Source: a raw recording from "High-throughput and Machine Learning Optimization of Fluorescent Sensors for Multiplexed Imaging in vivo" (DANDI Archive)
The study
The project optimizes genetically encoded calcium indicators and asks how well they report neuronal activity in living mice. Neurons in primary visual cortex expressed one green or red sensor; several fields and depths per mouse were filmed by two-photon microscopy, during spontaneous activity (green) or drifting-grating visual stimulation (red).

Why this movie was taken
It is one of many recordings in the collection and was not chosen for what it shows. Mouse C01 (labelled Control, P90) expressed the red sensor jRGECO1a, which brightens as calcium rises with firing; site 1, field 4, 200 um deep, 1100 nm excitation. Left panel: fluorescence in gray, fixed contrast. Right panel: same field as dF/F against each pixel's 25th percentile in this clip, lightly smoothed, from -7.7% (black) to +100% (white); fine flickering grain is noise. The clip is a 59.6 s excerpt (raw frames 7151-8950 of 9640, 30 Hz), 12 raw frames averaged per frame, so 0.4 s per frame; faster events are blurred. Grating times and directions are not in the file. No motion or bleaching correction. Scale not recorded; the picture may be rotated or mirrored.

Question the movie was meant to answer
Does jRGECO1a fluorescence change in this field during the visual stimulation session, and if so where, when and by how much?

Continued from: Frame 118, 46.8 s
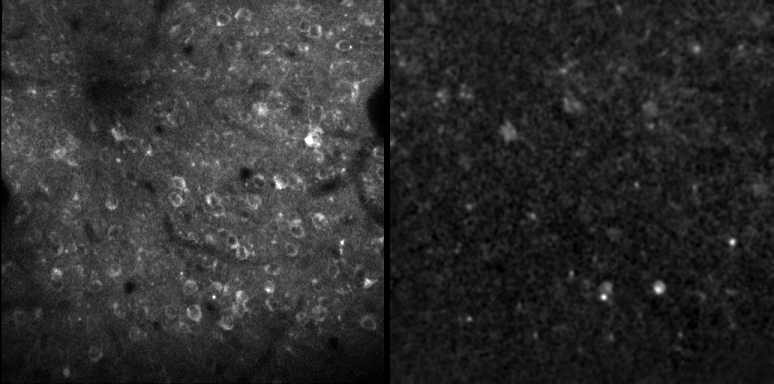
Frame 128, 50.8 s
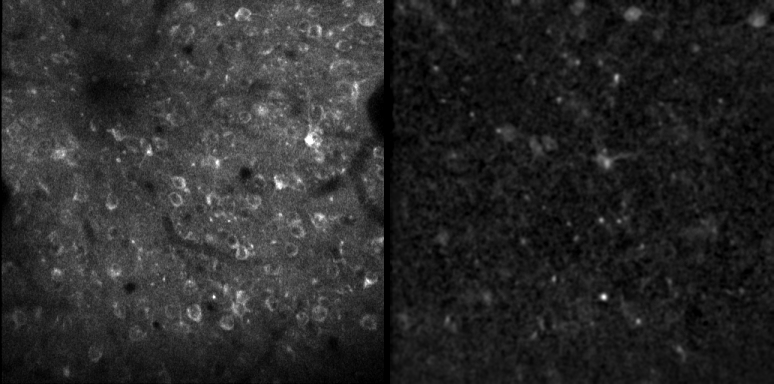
A shared rise lights a wide arbor and two neighbouring groups before a near-lull. From 47.2 s a more central neuron fires with its dendrites radiating from the soma. At the same moment fine branches spread around the dim triangular body beside the persistently bright soma, so the out-of-plane neuron that fired at 39.6 s fires again, about 8 s later. Neuropil in that half of the field lifts to about 10% and stays up to 48.4 s. A saturated spot on the central soma's flank fades with the dendrites by 48.8 s, while the soma stays modestly raised, so it is probably a proximal dendrite crossing the plane.

Two neurons near the vessel shadow, already weakly raised, then surge together by 48.8 s, with a process spanning them and branches beyond. Shared input could drive both; the apparent link may be one cell's dendrite passing the other, not evidence of a synapse. The farther cell fades first, by 49.6 s; the nearer one decays until 50.8 s, suggesting longer spiking.

At 50.8 s another neuron rises with a thin process, and neuropil has nearly settled. The spot beside a lower soma returns without that soma, strengthening the case for a separate neurite.

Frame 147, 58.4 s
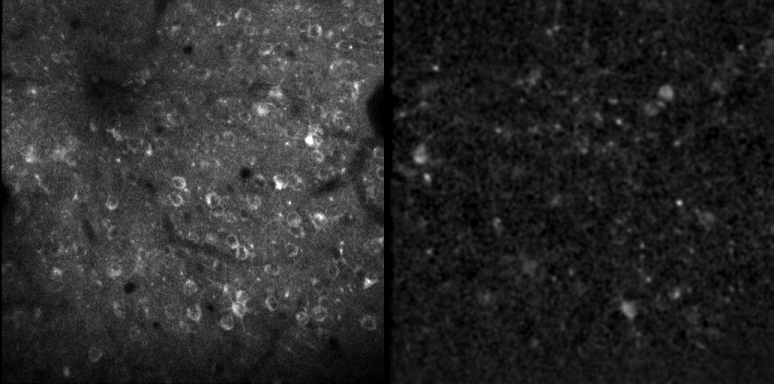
A near-lull ends with one neuron firing what is probably a strong, sustained spike burst, followed by staggered responses in others. The corner cell already raised at 50.8 s peaks at 51.6 s with dendrites and then fades, while the neuron with the thin process loses its signal by 53.2 s. The cell abutting the persistently bright soma is raised again from 52.8 s, strongest at 53.2 s.

At 54.4 s a vessel-side neuron is faintly raised. At 54.8 s it climbs as neuropil lifts slightly and a second soma flares, about 8 s after the last rise. By 55.2 s its soma saturates the dF/F scale and its dendrites glow, at least five by 56.0 s, including one thick branch, perhaps apical. The soma stays at the top of the scale until 56.8 s, so the neuron probably kept spiking. By 57.2 s its dendrites have largely cleared while the soma decays more slowly through 58.4 s. An immediate neighbour is raised only from 56.8 s, so the two may share input but did not peak together.

At 57.2 s an edge neuron opposite the large vessel lights up with dendrites, then declines, and a lower neuron rises at 58.0 s with its processes and is already decaying at 58.4 s.

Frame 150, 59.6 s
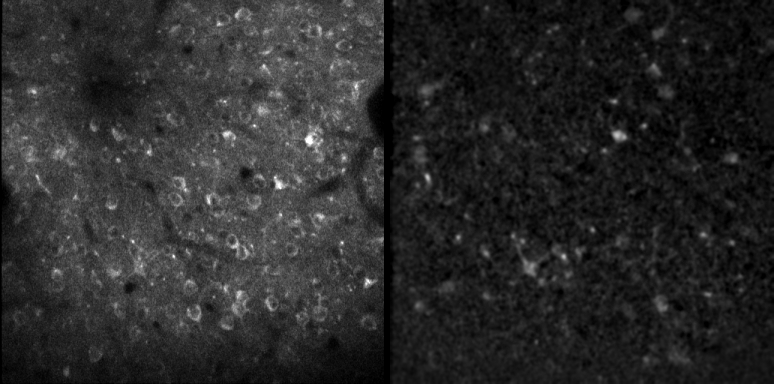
The clip ends with one neuron firing what is probably a short spike burst that briefly reveals its dendritic tree. This cell, on the lower side opposite the large vessel, is only faintly raised at 58.4 and 58.8 s. By 59.2 s its soma and several dendrites brighten together, some branching well away from the soma, which fits back-propagating spikes. By 59.6 s the soma is weaker and mainly the proximal dendrites and scattered spots remain, as expected if calcium is cleared after a brief burst; its neighbours and a small vessel beside it hold still.

The lower neuron raised at 58.4 s weakens over successive frames, as calcium clearance predicts, while a neighbour rises and then fades. A spot beside them flares only at 58.8 s, probably a neurite. A compact central soma builds from 59.2 to 59.6 s.

Across the clip, then, jRGECO1a reports sparse, staggered firing, with the strongest cells reaching at least 100% dF/F. That firing thickens about every 8 s, which suits a repeating stimulus, but without stimulus times the link to gratings remains indirect.

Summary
Pyramidal-like neurons in visual cortex integrate synaptic input and fire. Each spike admits calcium, which jRGECO1a reports until pumps and buffers clear it. Over this minute, most labelled somata stayed near baseline while small, changing subsets fired. Strong single-cell events lit soma and dendrites together, as at 3.6 s, 8.4 s, 13.2–13.6 s, 16.4 s, 30.4 s and 55.2–56.0 s, which fits spike bursts invading the dendrites. Dendritic signal usually faded within about a second, while somata took longer. Some neurons probably spiked for seconds, such as the vessel-side cell from 6.8 s and the edge cell from 14.8 to 16.4 s.

The subsets were not scattered evenly in time. Active cells and neuropil rose together about every 8 s, beginning near 6.8, 14.4, 22.8, 30.4, 38.4, 46.8 and 54.8 s, and each rise lasted up to about 4 s before a quieter spell. The first, at 6.8–10.4 s, was by far the largest. Smaller local clusters, as at 19.6 and 43.2 s, fell in the quieter spells. The tissue stayed within a tenth of a pixel in the plane and no group of cells dimmed as others brightened, so these changes are calcium signals rather than focal shifts, apart from movements too fast for 0.4 s averages.

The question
Fluorescence clearly changes. The changes sit in scattered somata, their dendrites and isolated neurite-like spots, with neuropil lifts of a few percent, up to about 9% across the field and 12% near the large vessel. They occur throughout, single events typically lasting under one to a few seconds, and they thicken every 8 s. The strongest cells reach at least 100% dF/F; the display ceiling, 0.4 s averaging and clip-based baseline prevent true peak values. The best evidence is at 6.8–9.2, 16.4, 31.2 and 55.2–56.0 s, where somata brighten strongly, several with dendrites; 29.2 and 42.4 s show sparse activity. The movie answers where and when clearly, how much only partly. Whether gratings caused the changes is supported but not shown: a published jRGECO1a protocol alternates 4 s of blank with 4 s of drifting grating (PMC4846379), which matches the 8 s cycle, but stimulus times are missing here.

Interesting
1. Dendrites usually recover before their soma (13.6–14.8 s, 56.0–58.4 s). Higher surface-to-volume ratio could speed extrusion, though low dendritic signal may simply sink into noise sooner. I am fairly confident of the pattern, less of the cause. Fast imaging with evoked spikes of known number could test it.

2. Population activity repeats about every 8 s, for seven rises, and one out-of-plane neuron beside the persistently bright soma fires in two successive cycles (39.6 and 47.2 s). Companion recordings with jRCaMP1b show the same 8 s cycle even more clearly, but two other jRGECO1a fields of this mouse do not show it convincingly. I am fairly confident of the rhythm in this field and moderately confident that gratings drive it. Aligning traces to stimulus, running and pupil records, and comparing with darkness, would settle it and reveal each cell's preferred direction.

3. Compact spots flare without an obvious soma, notably at 42.4 s. They could be axonal boutons or dendrites with local calcium entry. I am moderately confident they are neurites, less sure which kind. Volumetric imaging with a calcium-insensitive marker would test this, and sparse labelling would identify parent cells.

